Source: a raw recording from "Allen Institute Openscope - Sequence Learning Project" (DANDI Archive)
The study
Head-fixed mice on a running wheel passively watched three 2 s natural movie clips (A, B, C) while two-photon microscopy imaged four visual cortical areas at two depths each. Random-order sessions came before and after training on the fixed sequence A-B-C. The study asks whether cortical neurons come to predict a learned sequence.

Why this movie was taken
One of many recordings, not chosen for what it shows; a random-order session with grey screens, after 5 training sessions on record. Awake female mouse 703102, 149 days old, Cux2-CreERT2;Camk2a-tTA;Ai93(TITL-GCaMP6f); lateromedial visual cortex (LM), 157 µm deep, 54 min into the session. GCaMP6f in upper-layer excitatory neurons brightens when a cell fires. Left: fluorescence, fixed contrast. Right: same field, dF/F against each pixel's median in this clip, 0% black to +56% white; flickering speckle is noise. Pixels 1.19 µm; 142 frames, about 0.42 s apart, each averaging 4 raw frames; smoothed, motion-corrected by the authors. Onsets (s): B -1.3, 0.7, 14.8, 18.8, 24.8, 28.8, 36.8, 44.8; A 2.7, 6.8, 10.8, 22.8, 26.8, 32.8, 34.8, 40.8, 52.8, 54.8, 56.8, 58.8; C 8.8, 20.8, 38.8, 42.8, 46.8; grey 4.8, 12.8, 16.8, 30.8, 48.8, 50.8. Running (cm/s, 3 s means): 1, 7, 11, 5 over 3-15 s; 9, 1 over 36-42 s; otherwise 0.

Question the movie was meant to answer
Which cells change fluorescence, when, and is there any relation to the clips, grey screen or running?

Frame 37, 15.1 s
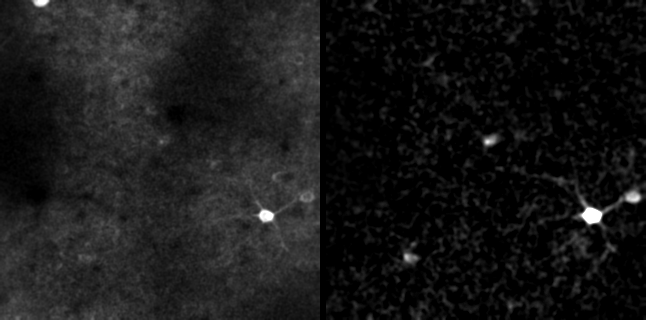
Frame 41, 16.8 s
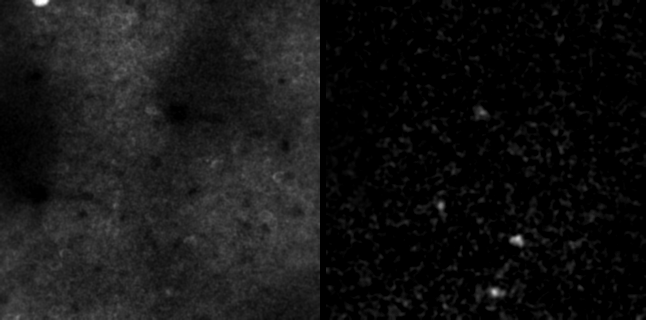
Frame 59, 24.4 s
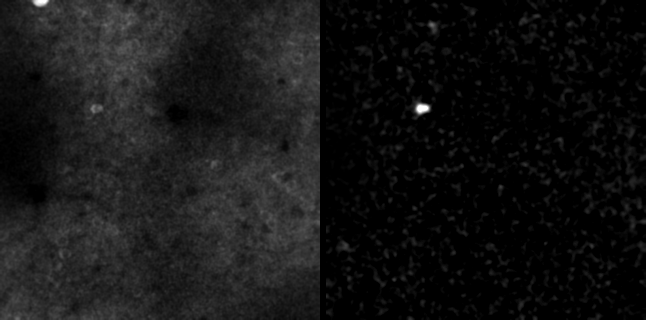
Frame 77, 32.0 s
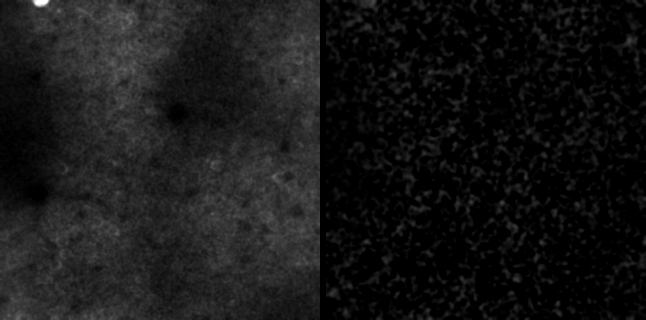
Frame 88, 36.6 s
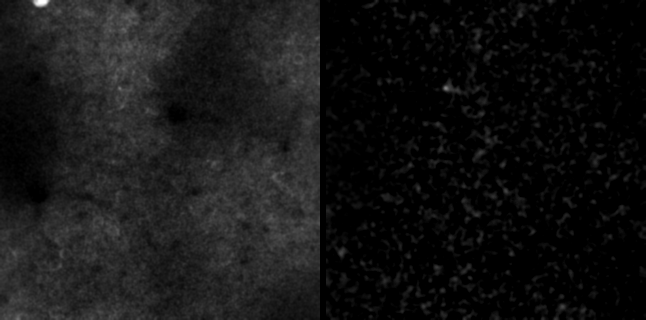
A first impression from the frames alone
With the mouse slow or still, B-onset firing is strong after grey and weak after another clip. The notes attribute the variable B-onset response to running or chance, but the preceding stimulus also sorts it. B after grey drove strong bursts with lit dendrites at 15.1 s and 18.9 s, the second with the mouse still. B after a clip gave one modest far-edge cell at 25.2 s, weak signals at 29.0 s and mainly one mid-field cell at 45.0-45.4 s. The only strong response after a clip (37.0 s) came during running. Two seconds of grey may let contrast adaptation or synaptic depression recover, and running may offset that adaptation. Reduced response to an expected A-B transition could contribute at 25.2 and 29.0 s, but not at 45.0 s, where C preceded B. There are very few showings, and running was only just ending at 15.1 s.

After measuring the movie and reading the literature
One cell's clip response, larger after grey screen
In a resting mouse one visual-cortex cell answered a film clip on 4 of 4 showings after a blank screen but clearly on only 2 of 11 after another clip, while the same cell fired strongly after another clip on half the showings on an earlier day, so the cause is not settled.

A small group of upper-layer LM neurons fires at the onset of clip B. The first reader proposed that, in a slow or still mouse, these cells respond strongly after grey and weakly after another clip because grey lets adaptation recover. The tests that would settle it (all onsets of the session, the pre-training session, pupil size) could not be run.

What is seen is mostly one cell. The far-edge soma reached 207 and 179% after grey and 0, 39, -1 and 8% after clips. Its right-edge partner leans the same way (p = 0.067). The midfield cell was larger after C than after grey, and the lower-left cell overlaps. The same field filmed a day earlier, without running, gave 54 and 26% after grey, 2-12% after A or C, and 61% after B. Together, the far-edge cell exceeded 20% on 4 of 4 grey trials and 2 of 11 clip trials: p = 0.015, but uncorrected for five cells, and p = 0.11 in the second session alone.

Three things limit this. First, in the main movie the two grey trials are also the first after a run, with responses falling afterwards; dropping the nearest trial still leaves p = 0.039. Second, four-frame averaging may favour the second session's grey trials, whose onsets fall early in a frame. Third, a preceding clip does not prevent strong firing. In a training session a week earlier, mouse still and B always after A, this cell ranged from 3 to 113%, with 5 of 10 above the smallest after-grey response; once all four named cells fired together. Yet grey trials still lean larger than those training trials (p = 0.053), so the contrast is not decisive.

Wider groups show no clear effect: B cells p = 0.067 and 0.31, A cells 0.50 and 0.38, C cells 0.63. These tests are weak, missing even a fourfold gain most of the time, so they cannot exclude a shared effect.

The leading account is large trial-to-trial variability seen through very few grey trials. Its source is untested: field brightness and other cells' activity did not predict the response. A real contribution from recovery after blank is a serious rival, about one in three; mechanism untested. Both are known kinds: unstable gain of movie responses (PMC8397750) and short-lived history effects in V1 (PMC10724159). The record reports no such analysis and no source paper was found.

Verdict: ordering partly confirmed, in one cell; cause cannot be told; low interest.

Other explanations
1. Recovery from adaptation or synaptic depression during grey, about 35% as a real contributor. For: far-edge 4 of 4; right-edge trend; survives dropping the 14.8 s trial (p = 0.039); an opened V1 paper finds stimuli more than 2 s back no longer matter (PMC10724159). Against: B after B gave 61%, that session's largest far-edge response (but 0 in the main movie); no time-since-last-B relation (rho 0.61, p = 0.20 and -0.50, p = 0.21); A cells p = 0.50, 0.38, C cells 0.63, B cells 0.31. These group nulls are weak evidence: injecting a 4-fold gain on grey trials was detected only 36% of the time, 2-fold 10%. Mechanism untested.

2. Arousal lingering after the 6-15 s run, about 30% for the main movie only (can coexist with others). For: still responses from 14.8 s fall with onset time, 207, 179, 39, -1, 8 (rho -0.9, n = 5). Against: activity proxies negative; wheel still; cannot apply to the second session, which had no running.

3. Suppression of the expected A-B transition, about 3%: training A-B responses reach 113%; not lower than random-session A-B (p = 0.14).

4. Running offsets adaptation: one trial (36.8 s), untested; the same 4 cells also fired together without running.

5. Four-frame averaging: could change peak sizes. In the second session the far-edge peak leans on onset phase (rho -0.63, p = 0.07), and both grey trials fall at early phases (0.16, 0.01); in the main movie there is no such relation (rho 0.03). It could exaggerate the replication, but is unlikely to turn about 0 into 207%.

6. Motion or display artefact, under 2%.

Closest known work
Nearest for history dependence: PMC10724159 (opened, passages): mouse V1 responses are modulated by the preceding grating, with influence gone beyond about 2 s. Same: preceding stimulus scales the response. Differs: V1, flashed gratings, populations.

Nearest for variability: PMC8397750 (opened, passages): mouse V1 L2/3 natural-movie responses are sparse, precisely timed episodes with unstable gain. Differs: V1, GCaMP6s, no stimulus-history sort.

PMC2860500 (opened, passages): areas 17/18, blank-to-pattern versus pattern-to-pattern responses. Differs: multiunit, 250 ms static patterns.

PMC8967903 (opened, passages): running and pupil relate to activity across areas including LM. Differs: no predecessor analysis.

PMC3789212 (opened, passages): contrast adaptation in anaesthetised mouse V1. Differs: gratings, anaesthesia.

PMC10849505 (opened, passages): V1 L2/3 sequence learning, no substitution prediction error. Differs: gratings; no grey-versus-clip test.

Jin and Glickfeld 2020 (rapid adaptation across mouse visual areas): seen only as a reference title in a check, not found by search, unread; a lead.

Left as new: only one LM cell's ordering with natural clips, which is not established.

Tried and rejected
ROI set of a check mislocated; redone in a check. All-ROI permutation: main movie mean z favours grey (p = 0.04), active-cell count does not (p = 0.24); other random movies mean z p = 0.27, 0.70, 0.23. Data-driven groups: main B 6 cells p = 0.067, main A 8 cells 0.50; second session B 11 cells 0.31, A 11 cells 0.38, C 9 cells 0.63; PM mouse B 1 cell 0.76; AM mouse A 1 cell 0.095, favouring grey. Power check on the second session's B group (14 cells under a slightly different selection): detection 2, 7, 10, 28, 36% at gain 1, 1.5, 2, 3, 4, so those nulls cannot exclude a shared effect. Frame phase, time since last B, pre-onset brightness and other-cell activity tested. V1 training control, another mouse: three B cells CV 0.43, 0.48, 0.89 and one 1.04 with the predecessor fixed. Expected-transition suppression not supported. My first draft called the training session decisive, read the group nulls as evidence against adaptation and omitted the p = 0.053 comparison; all three are corrected here.

